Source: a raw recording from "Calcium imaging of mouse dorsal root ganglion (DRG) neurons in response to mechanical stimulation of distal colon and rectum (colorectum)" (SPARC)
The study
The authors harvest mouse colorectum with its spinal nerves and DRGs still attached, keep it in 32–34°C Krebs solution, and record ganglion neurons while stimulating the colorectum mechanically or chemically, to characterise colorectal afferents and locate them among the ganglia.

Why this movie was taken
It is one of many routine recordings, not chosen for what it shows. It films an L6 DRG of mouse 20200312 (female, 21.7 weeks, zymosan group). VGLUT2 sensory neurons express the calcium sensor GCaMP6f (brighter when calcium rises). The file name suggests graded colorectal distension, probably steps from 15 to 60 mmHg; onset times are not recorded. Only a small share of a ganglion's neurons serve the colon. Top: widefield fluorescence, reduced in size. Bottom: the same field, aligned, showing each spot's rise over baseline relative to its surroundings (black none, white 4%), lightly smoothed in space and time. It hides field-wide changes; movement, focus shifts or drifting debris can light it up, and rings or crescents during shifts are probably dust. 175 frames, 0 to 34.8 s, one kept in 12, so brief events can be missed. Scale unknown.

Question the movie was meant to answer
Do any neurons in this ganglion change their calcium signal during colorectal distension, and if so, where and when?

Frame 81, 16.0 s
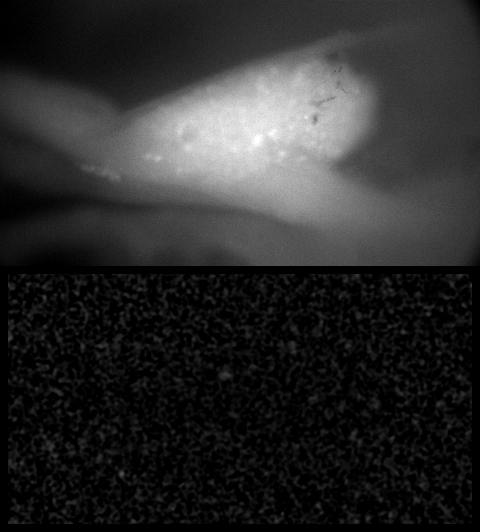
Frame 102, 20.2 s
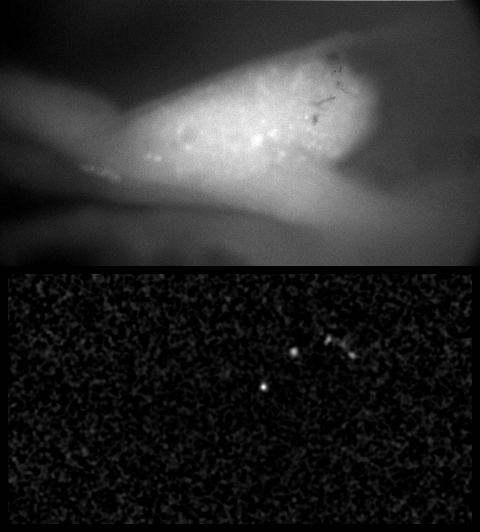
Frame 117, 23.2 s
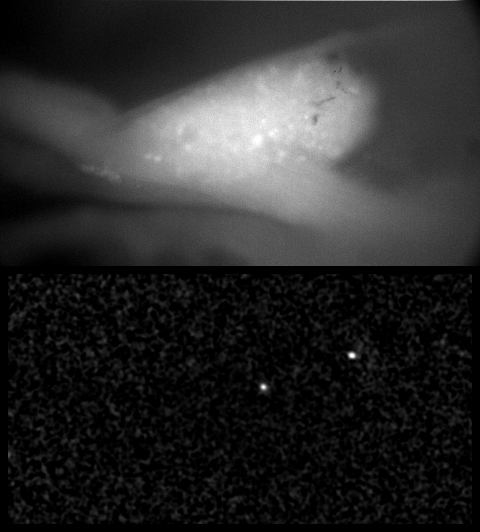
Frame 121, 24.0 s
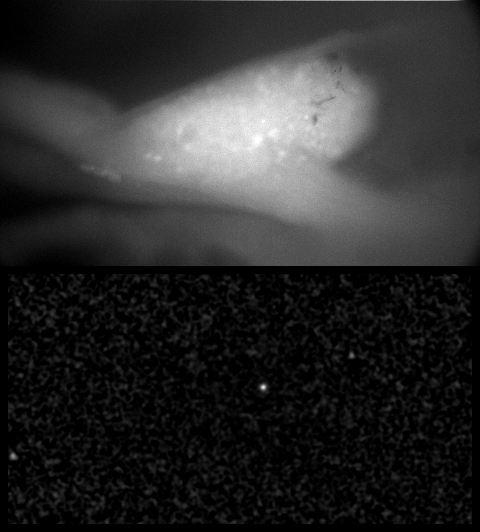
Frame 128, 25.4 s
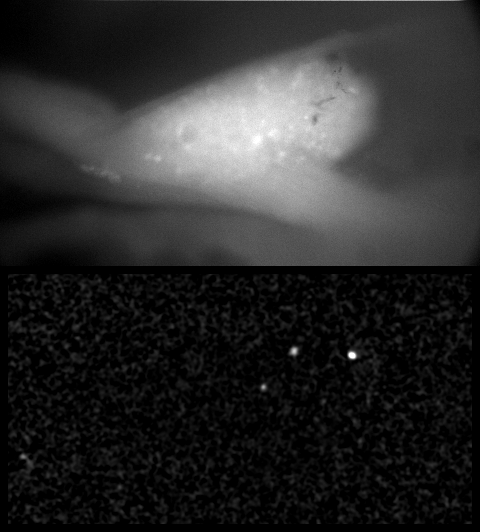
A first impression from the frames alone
The fleck neuron's slow, delayed build-up on one pull becomes almost immediate on the next. Seen: after the 18.5 s jerk this cell rises only slightly from 18.8 s and reaches the display ceiling at about 21.4 s. After the 25.0 s jerk it is at the ceiling by 25.2 s and goes on to about twice the peak rise (about 17 versus 8 per cent). Both pulls last about 5 s. Established: stronger stretch can shorten latency and raise firing in distension-sensitive afferents. Inference: the pressure may be encoded in latency as well as size. Equally, the first bout may have primed the ending, or the indicator's nonlinear response and residual calcium (about 2 per cent) may have made the second rise look steeper. Rapid sensitisation over seconds, in tissue from a zymosan-group mouse, would be more interesting than a simple threshold.

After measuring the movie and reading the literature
Gut nerve cell's second answer builds up faster
One nerve cell in a mouse ganglion built up its signal over about three seconds during the third bowel stretch and within about half a second during the fourth; a stronger fourth stretch is the simplest explanation, but the pressures were not recorded.

What cannot be tested comes first. There is no pressure trace, no repeat of an equal step and no saline control, and this cell is visible in one distension movie only. The cause is therefore inferred, for one cell and one pair of steps.

What is seen is solid. The cell near the dark flecks is silent through the first two steps and during mucosal shear in the same plane. In step three its raw fluorescence shows small bumps at 18.8 and 20.2 s and then climbs to about 7% by 21.6 s. In step four it reaches 5.7% at 25.2 s and a plateau of 11-13%. Half-rise falls from 2.6 s to about half a second. Motion, blur, saturation and random-location controls do not reproduce it, and it survives an assumed correction for indicator nonlinearity. Subsampling limits timing to about 0.2 s, far below the difference. One correction: a weak signal appears within 0.2-0.4 s of both jerks, perhaps partly from a neighbouring streak, so the build-up changes, while a shorter first-spike latency is not shown.

The likeliest account is ordinary (about 65%). The source uses 15, 30, 45 and 60 mmHg steps of 5 s and defines neurons answering only noxious pressure. If the steps ascend, the cell was near threshold in step three and above it in step four. The nearest paper I opened, Guo 2019, says threshold stimuli evoke only a few spikes over seconds and that GCaMP6f signals summate. What remains new is one cell's rise time on two steps.

Other cells do not settle it. Of eight cell-in-movie traces responding in two or more steps, three go from slow to fast; only this one becomes both faster and clearly larger. Against the pressure account, neuron H in Lyr1_1d became faster but smaller, cell C answered step three and not four, and B shrank from step to step. Against priming, five of the eight did not speed up this way, including B and a strong neuron of mouse 20200827 that began later steps elevated. Residual calcium alone is unlikely, since similar levels in step three did not trigger a steep rise.

A slow filling ramp is disfavoured because ganglion displacement plateaus early and relaxes while the cell climbs, but local wall contraction or creep stays possible: two other cells rise at 19.4-20 s, and several cells in this ganglion start late within their steps. Equal and randomised steps with rest, a pressure log and full-rate frames would decide it.

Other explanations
1. Priming by the previous bout (about 12%, may add to the main account). For: order, residual 1.4%, and H in Lyr1_1d (faster though smaller). Against: five of eight multi-step traces do not go slow-to-fast; B's half-rise is 0.2-0.6 s throughout; C does not respond again; the 20200827 neuron starts steps 3-4 elevated yet keeps half-rise 0.6 s. Those cells may be of other classes. Zymosan: no saline movie was available.
2. Pressure lag, wall creep or contraction in step three (about 15%). For: cells C and E rise at 19.4-20 s, near this cell's second bump; B dips near 27.6 s within step four; responses in this ganglion are loosely locked to steps, several starting 1-2 s late. Against a slow filling ramp: ganglion displacement plateaus by about 18.8-19.2 s then relaxes while the cell climbs, and B reaches half-rise in 0.4 s. Ganglion motion is only a proxy, and B may have a lower threshold.
3. Residual calcium or indicator nonlinearity alone (about 5%). Against: the cell stood at 1-1.8% at 18.8-19.2 s and 3.2% at 20.2 s without a steep rise; difference survives linearisation, with an assumed exponent.
4. Chance spontaneous activity overlapping the steps (about 2%). For: A2 and K in Lyr2_1d are active outside steps. Against: this cell is flat for 18 s before step three.
5. Motion, focus, debris or display (under 1%): rejected.

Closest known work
Nearest, opened: PMC6513768 (Guo 2019). Same: ex vivo colorectum-DRG preparation, graded 5 s steps, HT-muscular L6 neurons, the statement that threshold stimuli evoke few spikes, and summation with rate; Figure 3B caption says graded distension responses are shown. Left as new: only one cell's measured rise time on two successive steps.
PMC7991386 (source, opened): same stimulus and classes; no rise-time analysis in passages read.
PMC13254814 (opened in part): bladder afferents recruited only by noxious steps spaced 3 min; different organ, no matching latency passage found.
PMC3791392 (opened in part): stretch-activated calcium transients in mouse colon afferent endings with muscle paralysed; no step-history comparison found.
PMC4220011 (abstract only): sensitisation by inflammatory mediators, not by a stretch seconds earlier.
My searches found no paper reporting slow-then-fast responses over successive colorectal steps in one HT cell; the search covers titles and abstracts only.

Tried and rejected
My first draft said no other cell showed slow-then-fast; a census found two weaker cases, so that statement is withdrawn. Same cell in Lyr1_1d and Lyr2_1d: flat; the nearby cell at y=100 is different. The 20200827 neuron looked slower in step 1 (a check plot), but half-rise is 0.6 s in every step. A2 in Lyr2_1d is not cleanly step-locked. In the 20200828 L2 movie the brightest cell rises only near 31-32 s. Decay is slower after step 4 than step 3 (fitted 3.1 versus 1.0 s); afterdischarge and calcium load cannot be separated. Needed but impossible here: pressure trace, equal or randomised steps, saline controls, full-rate frames.

